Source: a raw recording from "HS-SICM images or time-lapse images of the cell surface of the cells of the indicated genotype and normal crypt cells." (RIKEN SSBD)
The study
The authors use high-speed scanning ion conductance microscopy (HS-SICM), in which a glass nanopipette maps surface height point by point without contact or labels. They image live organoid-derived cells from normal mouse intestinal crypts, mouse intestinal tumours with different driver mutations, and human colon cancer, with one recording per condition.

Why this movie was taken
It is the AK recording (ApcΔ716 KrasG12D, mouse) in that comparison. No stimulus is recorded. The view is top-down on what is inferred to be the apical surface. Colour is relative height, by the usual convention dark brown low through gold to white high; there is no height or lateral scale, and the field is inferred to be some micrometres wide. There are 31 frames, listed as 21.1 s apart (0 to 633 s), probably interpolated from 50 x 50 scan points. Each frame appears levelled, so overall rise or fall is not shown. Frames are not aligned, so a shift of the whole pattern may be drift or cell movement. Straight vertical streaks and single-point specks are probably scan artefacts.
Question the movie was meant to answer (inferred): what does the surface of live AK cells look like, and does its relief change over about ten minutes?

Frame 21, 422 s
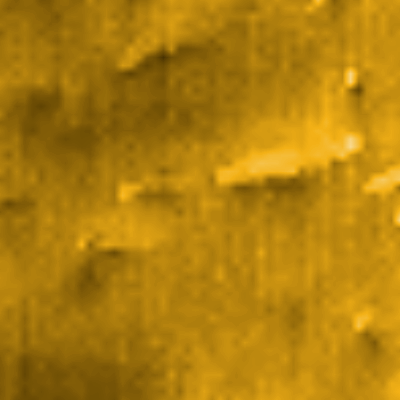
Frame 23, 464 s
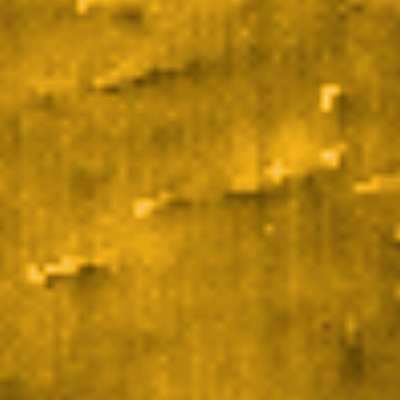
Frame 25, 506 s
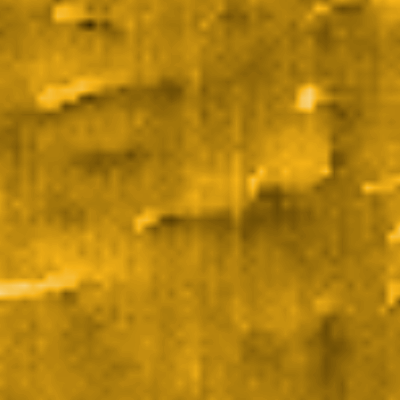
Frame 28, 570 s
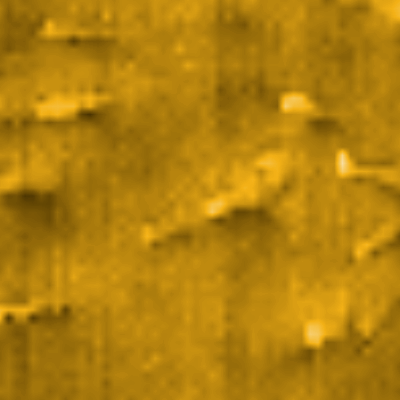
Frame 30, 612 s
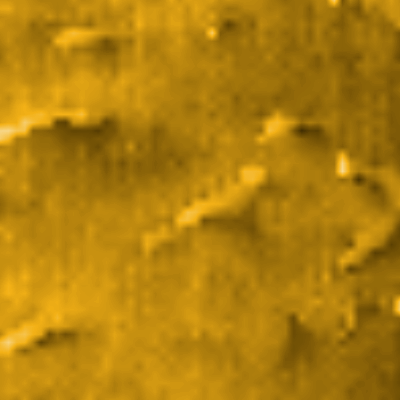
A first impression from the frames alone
One membrane patch goes through three rise-and-fall cycles with nearly even spacing. Frames: the patch stands as a crest at 380-422 s, is broken at 464 s, is a thick band or block at 485-506 s, is low and fragmented at 549 s, is a lobed ridge or fold at 570-591 s, and fragments again by 633 s. The low points (464, 549, 633 s) are about 85 s apart. The notes describe each rise and fall but not the rhythm. Known: actomyosin cortices in other cells can pulse over roughly a minute to a few minutes, and excitable Rho/actin networks can oscillate. Inference: this patch may be a local cortical oscillator, each time with a different shape (crest, block, ridge). Three cycles sampled every 21 s could also look regular by chance.

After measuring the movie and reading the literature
No real rhythm in one remodelling membrane fold
A raised fold on one living mouse intestinal tumour cell shortens, sinks clearly once, partly rises again and starts to sink again over about four minutes, but three evenly spaced cycles cannot be shown.

First, what is missing. A rhythm needs several complete cycles, and a cortical oscillator needs an actin, myosin or RhoA signal. This movie has one complete cycle of one patch on one cell, and height only, so neither can be established. The periodicity tests that could be run came out against the claim: none of 12 was significant for any lag of 63-106 s.

The patch does change. After drift correction, a bright crest at 380 s becomes a shorter block by 485-506 s, sinks at 549 s, returns as a narrow ridge at 591 s and fades. Of the three claimed lows, one is clear. At 549 s peak height in the tight window falls from 126 to 84, then recovers to 124; 6 of 12 measures are deeper than 98% or more of dips elsewhere in this movie, though area alone is not unusual. The 464 s low is weak: 2 of 12 measures, both of raised area, are unusual, while height barely dips or rises. The last low is not unusual in any of 12 measures, and in three of four windows the patch reaches it at 612 s, not in the final frame.

Some results favour the reader. The area dips at 464 s, 85 s before the 549 s low, and peak-height autocorrelation at 84 s (0.20, p about 0.12) is higher than in 98% of other AK windows. Both are selected from many measures on a patch chosen by eye, and similar autocorrelation occurs by chance in 2-11% of windows in the five movies. An injected oscillation of only 20 units scored higher (0.29).

The crest's left end retreats steadily from 380 to 506 s, so crest and block look like stages of one fold shortening. The retreat is not one-way: the edge moves back at 570-612 s, when a ridge regrows to the old height but about half the area.

Levelling and rendering could create shallow dips such as that at 464 s. They are less likely to explain 549 s, which survives local background correction and agrees between odd and even scan columns, although streaking is highest in that frame.

I infer irregular loss and regrowth of a ruffle-like sheet; the cause is untested, and a single contraction pulse remains possible. Dynamic ruffles were already seen by SICM in osteoblasts (PMC7961864). What remains is one more example at finer time steps. The source paper was not found.

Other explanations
1. Local cortical (Rho/actomyosin) oscillator near 85 s. For: one clear dip and re-rise; area dips at 464 s, 85 s before it, in two windows. Against: no significant periodicity in 12 of 12 tests, third low early and not unusual, a different shape each time, no reporter. About 5%.

2. Aperiodic actomyosin pulse. For: one dip and recovery over about 85 s. Against: ruffle loss and regrowth predicts the same; height cannot tell them apart. Perhaps 20% as the cause beneath the best explanation; untested.

3. Scan, levelling, rendering or drift artefact. For: streaks, per-frame levelling, interpolated rendering, drift of about one scan point per frame; fine-scale noise is higher at frames 30-31 (21-22 against 15-18). Against: the 549 s dip survives drift correction and local background, appears in green alone, and odd and even columns agree; streak index at frame 27 is the highest of frames 19-31 (8.5 against 5.1-8.0), so streaks cannot be wholly dismissed there. About 7% for the 549 s dip; more likely for the 464 and 612-633 s lows.

4. Different folds passing one place. For: shape differs each time. Against: neighbouring features stay aligned. About 15%.

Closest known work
Nearest opened: PMC7961864 (passages), SICM of living osteoblasts with dynamic sheet-like dorsal ruffles, about 1 x 0.8 um and 100-300 nm high. Same: fold-like, fast-changing protrusions seen by SICM. Differs: cell type; 68 min per image, so too slow to follow a fold. Left as new: only that one fold on one AK cell is followed at 21 s steps through a loss and partial return, a new example and not a new behaviour.

PMC10238495 (passages opened): zebrafish actin microridges with temporally periodic strain fluctuations and rearrangements. Differs: fluorescence, squamous skin cells, planar flow rather than height.

PMC7043108 (opened; little relevant text returned): review of pulsed actomyosin contractions in morphogenesis.

PMC9206115 and PMC7380942 (search results only, not opened): excitable Rho/F-actin waves; periodic Rho GTPase waves in migrating cells.

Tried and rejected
Five drift-corrected windows, and a floating window (+-2 scan points): area 89, 83, 73, 83, 77, 74, 84, 59, 47, 47, 55, 35, 43.
Steep-fold area did not follow the claimed lows: 47 at frame 23 against 39 at frame 22, 48 at frame 27 against 39 at frame 26 (tight window).
Count of raised pieces did not show fragmentation at 464, 549 or 633 s in the main window (one piece each; four at 528 s), although small breaks are visible by eye.
My own first reading, that the 464 s low is absent in every sense and the left end is simply lost, was too strong; a check corrected both.
Tests that could not be run: a record longer than three periods, and any actin, myosin or RhoA signal.

